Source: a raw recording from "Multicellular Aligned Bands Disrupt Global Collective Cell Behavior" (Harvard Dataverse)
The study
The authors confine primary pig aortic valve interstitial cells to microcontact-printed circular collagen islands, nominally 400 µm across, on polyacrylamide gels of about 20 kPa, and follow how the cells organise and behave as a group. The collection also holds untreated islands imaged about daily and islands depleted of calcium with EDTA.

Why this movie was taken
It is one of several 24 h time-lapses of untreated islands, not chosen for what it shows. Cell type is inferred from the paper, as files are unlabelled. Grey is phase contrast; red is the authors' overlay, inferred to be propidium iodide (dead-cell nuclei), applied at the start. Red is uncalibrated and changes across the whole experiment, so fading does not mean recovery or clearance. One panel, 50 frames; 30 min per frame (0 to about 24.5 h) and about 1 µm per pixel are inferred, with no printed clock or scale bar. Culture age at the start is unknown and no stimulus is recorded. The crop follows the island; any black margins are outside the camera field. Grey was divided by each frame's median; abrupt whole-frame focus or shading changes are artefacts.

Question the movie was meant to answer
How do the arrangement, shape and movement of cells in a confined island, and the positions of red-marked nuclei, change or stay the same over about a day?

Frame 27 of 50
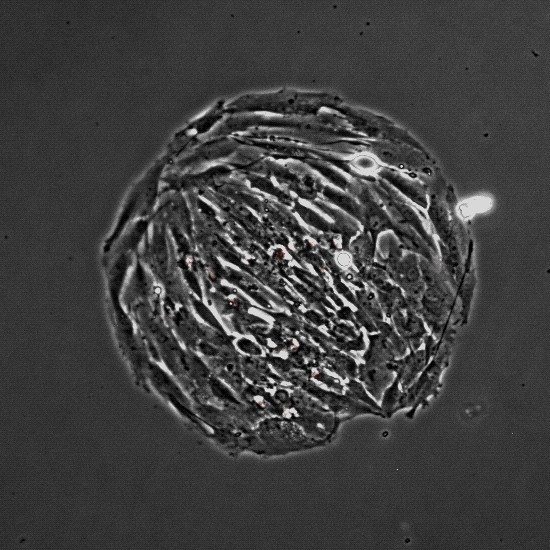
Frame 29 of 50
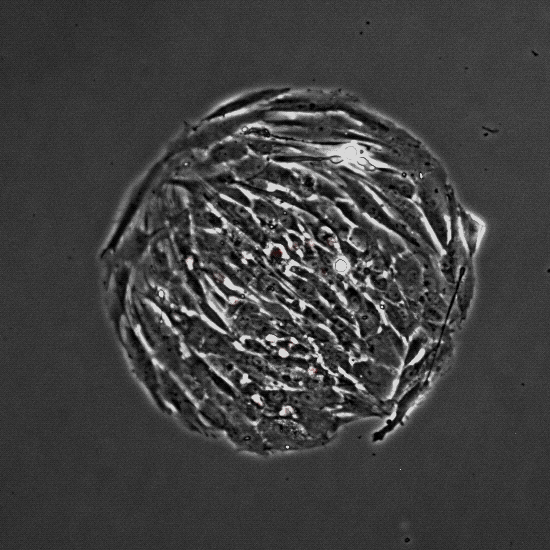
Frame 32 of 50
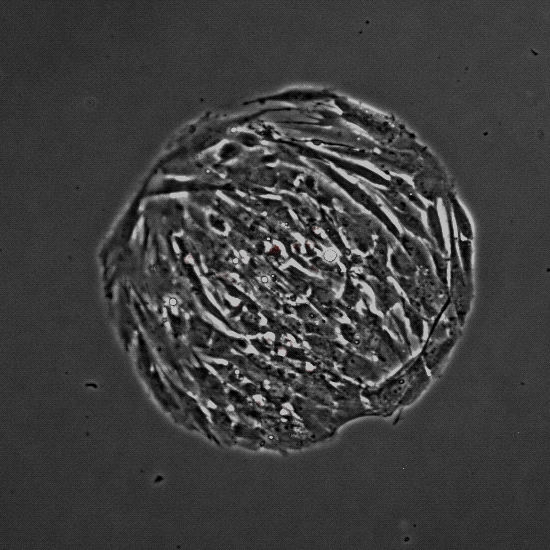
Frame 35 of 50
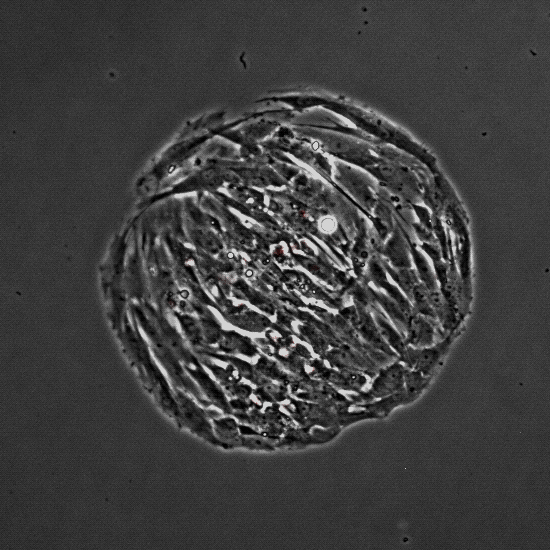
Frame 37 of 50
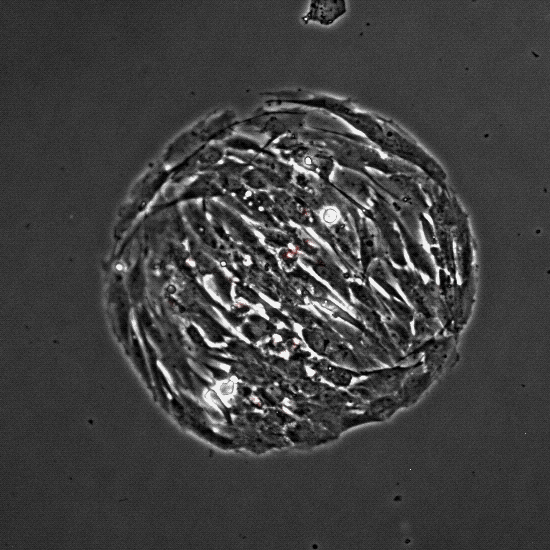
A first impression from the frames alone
A taut strand reappears on nearly the same chord across the band's end. A thin, straight, dark strand roughly 100 µm long cuts across the lower-right rim in about frames 26-32. It fades, returns farther inward around frames 37-38, fades again, and is long and straight in frames 48-50. Band spindles end on it at steep angles, much like muscle fibres on a tendon. Recurrence in one place after apparent dissolution suggests that the local geometry keeps rebuilding a load-bearing structure. It could be one very elongated myofibroblast or a multicellular actomyosin cable.

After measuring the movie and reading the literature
Thin rim cells, not a rebuilding tendon
At the edge of one round island of pig heart-valve cells, a thin dark line that seems to vanish and return was, in three appearances, more likely three passing cell shapes near a border between two cell directions than one tight cable rebuilding itself; neither cell identity nor force could be tested.

What cannot be tested comes first: no membrane, actin or force signal exists here, so cell identity was established by label in 0 of 3 episodes and tension in none.

In this island a diagonal band of spindles meets, at the lower right, cells lying along the rim. A thin, straight, dark line appears there in frames 24-32, 37-38 and 48-50. Clean traces are straight to within about a pixel and 3-4 px wide, up to 130 px long. It truly goes: the final chord is 98% dark in frame 50 but 37-47% in five of five sampled gap frames, while whole-island sharpness stays similar.

Only two of three episodes share a chord: frames 32 and 50 differ by 8 degrees and 4 px, but frame 37 by 40 degrees and 26 px. The first line moves. Its upper tip travels about 65 px, and the dark body at its lower end pushes past the rim and withdraws, as a crawling spindle cell with a tail would. The second lies along another spindle. The third forms where a nucleated rim cell already lay. Successive cells are therefore the best reading, at about 70%, but this is inferred by eye.

The border between cell directions was tested separately. At the strand it is steep in 4 of 19 early frames, 13 of 13 in frames 20-32, 14 of 15 in the gap 33-47 and 3 of 3 at the end. It is steep before the first strand and before the last. Four control sectors give 0 of 50; the band's opposite end gives 50 of 50. Against this, only 8 of the 15 gap frames pass when clear rim order is required, and order is weakest in frames 33-40, just after the strand goes. So the border is not shown to be independent of the strand throughout, nor present from the start.

Two other islands also have a steep border, in up to 43 and 20 of 50 frames. A recurring strand was seen in 0 of 3 other movies, weakly tested. Two line detectors were not specific and give no strand count.

Cropping is unlikely to be the cause, since the island centre is steady, but half-hour sampling can blur who is who. Circumferential boundary cells on circles (PMC8478414) and retracting cell tails (PMC7463699) are published; what remains is one more instance. The source paper could not be opened. Labelled membranes with ablation would decide.

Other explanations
1. One very elongated cell that persists and returns as the same cell (about 12%). For: single-cell look of the first strand. Against: the line is gone by frame 33 and the last arises where a nucleated rim cell lay. Needs a labelled track; cannot be run.
2. Actomyosin cable, perhaps multicellular, rebuilt at the band's end (about 10%). For: straight; frame 32 and 50 lines nearly coincide; rim coherence falls after the first strand goes. Against: moving tips, protruding end, frame 37-38 line off the chord, steep border already in frames 20-23 without a strand. Needs actin, myosin and ablation; cannot be run.
3. Local height or focus change, or cells stacked above one another (about 5%). Against: sharpness similar in frames 26-50, nuclei visible at the site in the gap. Needs a focal stack; cannot be run.
4. Fold or debris fibre (about 3%). Against: ends join cell bodies and change shape.

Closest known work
Nearest opened: PMC8478414 (passages). Fibroblasts on 344 um printed circles; 3T3 boundary cells stay circumferentially aligned and elongated, and the authors say all previous works showed circumferential alignment of non-epithelial cells on circular patterns. Same: elongated rim-parallel cells on a confined circle. Different: other cell types and no transient thin strand.
PMC7463699 (opened passages): polarized Rat2 fibroblasts with a tail-like rear; peripheral stress fibres under high tension end in rear adhesions; rear retracts in migration. Same: thin tail and retraction. Different: single cells.
PMC10881163 (abstract only): fibroblasts make irregular, abrupt retractions of a narrow trailing edge.
PMC10019763 (abstract only): perpendicular myoblast bilayers; relevant only if cells are stacked here, untested.
PMC4309897 (abstract only): multicellular contractile cables at epithelial gaps; no cable shown here.
Left as new: only this instance, thin rim lines near the end of a band in one valve-cell island.

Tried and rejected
Went against my reading or failed:
- Whole-island dark-line detector: dominated by cell bodies.
- Rim detector: hits in 49 of 50 main frames. Stricter thin-line detector: hits in 50 of 50, and in the strand sector (azimuth 0-60) in at most 5 of the 12 frames where strand one or three is seen by eye, plus 7 frames without either. Neither is a count of strands or proof that strands are common elsewhere.
- Lines elsewhere near the rim: upper-left frames 10, 12, 14 reach only 0.78-0.83 dark; upper-right frames 43-44 reach 0.95-1.00. So the comparison lines are mixed and may include cell bodies.
- Centres for 10-1 and 13-1 were about 33-36 px wrong in checks and first border test 39; only a check, with corrected centres, is used.
- First report's 'persistent border': narrowed, see border test.
- Rim-box orientation in a check was noisy in the gap (coherence 0.08-0.43).
- First island segmentation covered the field.
Could processing make it? The crop follows the island, but its centre is steady in sampled frames 22-50 (x 291-293, y 271-276). Per-frame median division cannot draw or move a local line. No projection or averaging is stated. The 30-min sampling can make different cells look like one returning line, or hide continuity of one cell.

